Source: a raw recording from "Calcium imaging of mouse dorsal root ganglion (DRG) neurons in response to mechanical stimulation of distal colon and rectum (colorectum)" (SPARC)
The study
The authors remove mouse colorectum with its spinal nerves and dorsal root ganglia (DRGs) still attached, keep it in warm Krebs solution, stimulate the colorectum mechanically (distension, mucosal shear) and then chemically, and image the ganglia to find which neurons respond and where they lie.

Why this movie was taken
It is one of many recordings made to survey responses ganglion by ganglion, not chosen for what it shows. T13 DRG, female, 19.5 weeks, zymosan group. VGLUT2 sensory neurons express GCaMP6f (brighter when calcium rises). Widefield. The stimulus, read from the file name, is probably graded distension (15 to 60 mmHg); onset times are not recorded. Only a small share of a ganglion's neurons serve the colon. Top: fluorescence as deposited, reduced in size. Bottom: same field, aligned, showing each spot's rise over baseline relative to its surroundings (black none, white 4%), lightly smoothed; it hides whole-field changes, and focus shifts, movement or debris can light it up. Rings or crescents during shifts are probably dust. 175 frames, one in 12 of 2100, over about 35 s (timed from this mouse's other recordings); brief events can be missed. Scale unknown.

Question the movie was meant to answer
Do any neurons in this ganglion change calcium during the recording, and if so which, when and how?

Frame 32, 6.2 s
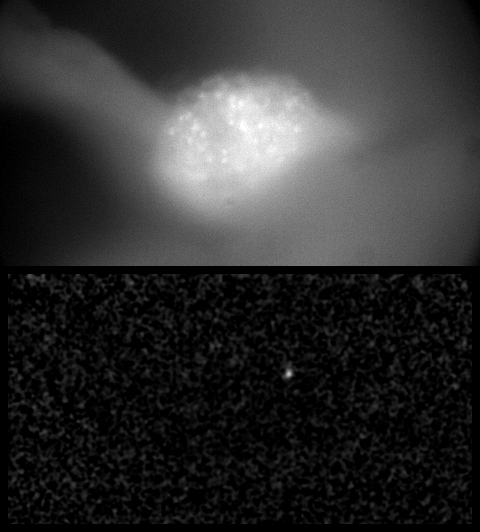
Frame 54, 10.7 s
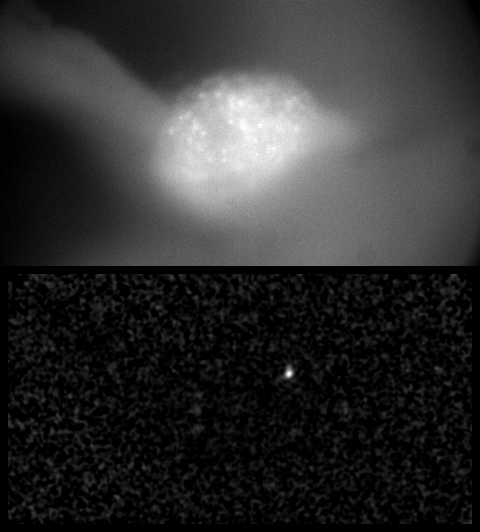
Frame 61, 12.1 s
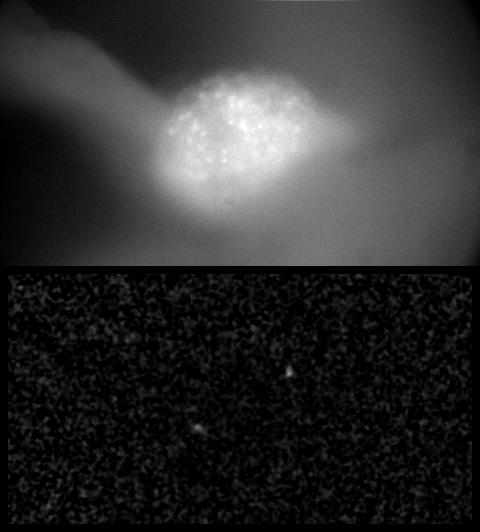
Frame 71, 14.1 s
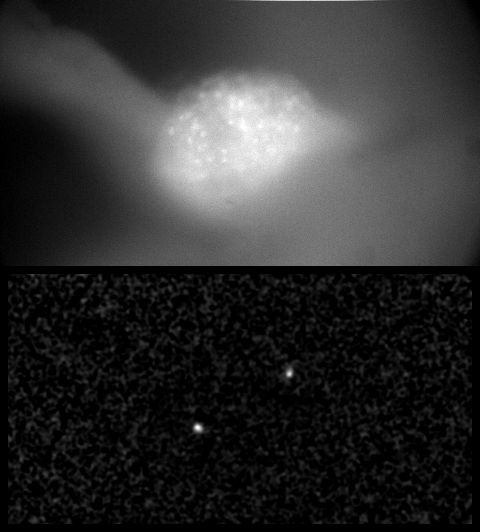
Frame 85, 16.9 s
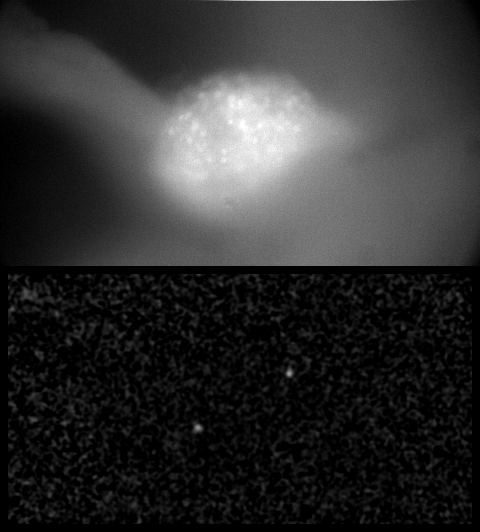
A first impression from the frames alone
Firing may be strongest during the weaker probable steps and absent during the strongest. Frames and notes show strong loads between 5.8 and 14.5 s, one small transient in the displacement of 19.7 to 24.3 s, and nothing in that of 26.1 to 31.0 s. The two shift onsets are about 6.4 s apart. Stepping back by that spacing puts earlier steps near 13 s and 7 s, and the L2 recording mentioned in the summary has a shift at 13.1 s. On that timing the first cell's lull near 12.1 s falls close to a gap between steps and its recovery at 13.1 to 13.5 s close to the next onset. This is inference. Afferents usually respond more, or saturate, as pressure rises, so an inverse order would suggest strong adaptation, silencing after sensitized discharge, unloading of the ending as the wall deforms, or conduction block from traction on the nerve. Against it, the first cell fired at 1.4 s and began its main load before about 7 s.

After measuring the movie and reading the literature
Two gut-nerve cells fell silent during strongest stretches
In one recording, two of two clearly active sensory neurons fired mainly during what were probably the two gentlest of four gut stretches and almost not at all during the two strongest, but their firing did not reliably keep time with the stretches, so running down with time explains it as well as any reversed sense of pressure.

What cannot be tested comes first. Pressure was not recorded with this file, only one ascending series exists, and pressure order equals time order. The test that could be run, whether firing follows the steps, was not significant for any of three sites (p = 0.15, 0.15 and 0.84).

The order of events is nevertheless real. An L2 recording from another mouse shows four held displacements of growing size at about 6.6-11.3, 13.0-17.8, 19.5-24.3 and 25.9-31.0 s. The main movie's last two steps fall at the same times and the first two appear as shifts of a fraction of a pixel, though the onset at 13 s is not visible here. The source methods give 5 s steps of 15 to 60 mmHg; ascending order is inferred.

Two of two clearly active neurons were active in the first two windows and near baseline in the fourth. Measured from the raw fluorescence against a baseline before the steps, cell 1 averages 5.2, 4.0, 0.5 and -0.5% and cell 2 averages 0.6, 4.2, 0.1 and 0.1%. A small third spot fires only in step 1. Drift of about 1% limits the values near zero. Only cell 1 declines from the first step on; cell 2 is strongest in the second.

Processing is unlikely to have produced this. The loads are present in the unfiltered top panel, and transients pasted at both sites in steps 3 and 4 were recovered down to quarter size. One frame in 12 was kept, so a very brief single spike could be missed, but sustained firing could not.

The reading as an inverse response to pressure stays open. For it, or for adaptation, cell 1 rises at both early step onsets and falls at both ends, and all three sites are silent under shear. Against it, cell 1 burst at 1.4 s before any displacement, its load began before window 1, cell 2 climbed in the gap after step 1, and both were fading within step 2. By step 4 almost nothing was left to suppress, and neither rebounded at release.

In the same ganglion at another focal plane, one small transient occurs at cell 1's site in step 1 and none later; of five spots lit there, none peaks in steps 3 or 4. That is one of five movies, and not shown to be an independent trial.

Run-down of intermittent or distension-started firing is the best account (about 48%), then a rapidly adapting low-threshold afferent (about 30%), for which PMC6288476 is general support. PMC7991386 contains no class that responds only to weak steps in the passages read. Steps in random or descending order would decide it.

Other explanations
1) Low-threshold, rapidly adapting afferent that desensitises over closely spaced steps, about 30%. For: cell 1 rises at both early onsets and falls at both ends; faster adaptation of splanchnic muscular afferents is reviewed in PMC6288476. Against: p = 0.15, burst at 1.4 s, load before window 1, cell 2 strongest in step 2.
2) Contraction or tone change of the wall set off by filling, about 10%. For: slow loads. Against: wall not imaged, cells 1 and 2 not synchronous.
3) True suppression by strong distension (unloading, silencing, conduction block), about 8%. For: 2 of 2 cells near baseline in step 4; 2 spots in Lyr1_2 fire after release. Against: both main-movie cells were already decaying in step 2 and almost at baseline before step 4, and 0 of 2 rebound after 31 s.
4) Defocus, movement, alignment or display effect, about 4%. Against: injections recovered at both sites and texture kept. Residual misalignment up to about 0.5 px in steps 3-4 remains.

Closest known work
Nearest: PMC7991386 (opened in part): same preparation and step program; cells classed by threshold, no inverse-order class in the passages read. Left as new: only a description of two cells in one series. PMC6513768 (opened in part): same group, lumbosacral DRG, same steps and classes; GCaMP returns to baseline in 1-2 s, so long loads imply continuing spikes. PMC6288476 (review, passages): splanchnic muscular afferents adapt faster than pelvic ones; does not describe silence at the strongest steps. PMC6971316 (passages): whole splanchnic nerve activity rises steadily during ramp distension; three phasic distensions are given to reach a stable response; opposite direction with pressure. PMC3791392 (passages): maintained stretch gives ongoing discharge in spinal endings; no pressure series.

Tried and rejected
Late blindness: rejected by injection at both sites and by texture; in the first injection the quarter-size transient in step 4 stayed below zero on a drifting baseline, so it was redone against the local level. Baseline choice: my first table used steps 3, 4 and post as reference, which sets step 4 near zero; with a pre-step baseline the order is the same. Step-locking: not significant. Lyr1_2 as a simultaneous copy: not established. Sign-flipped search: the main movie has dips of 1.4-1.7% near cell 1 and 2b late, mostly drift from a baseline that includes their active period, so late values below zero are not evidence of inhibition. Crescents at (228, 389) in steps 3-4: dust-like rings. Far-left spots: outside the ganglion.

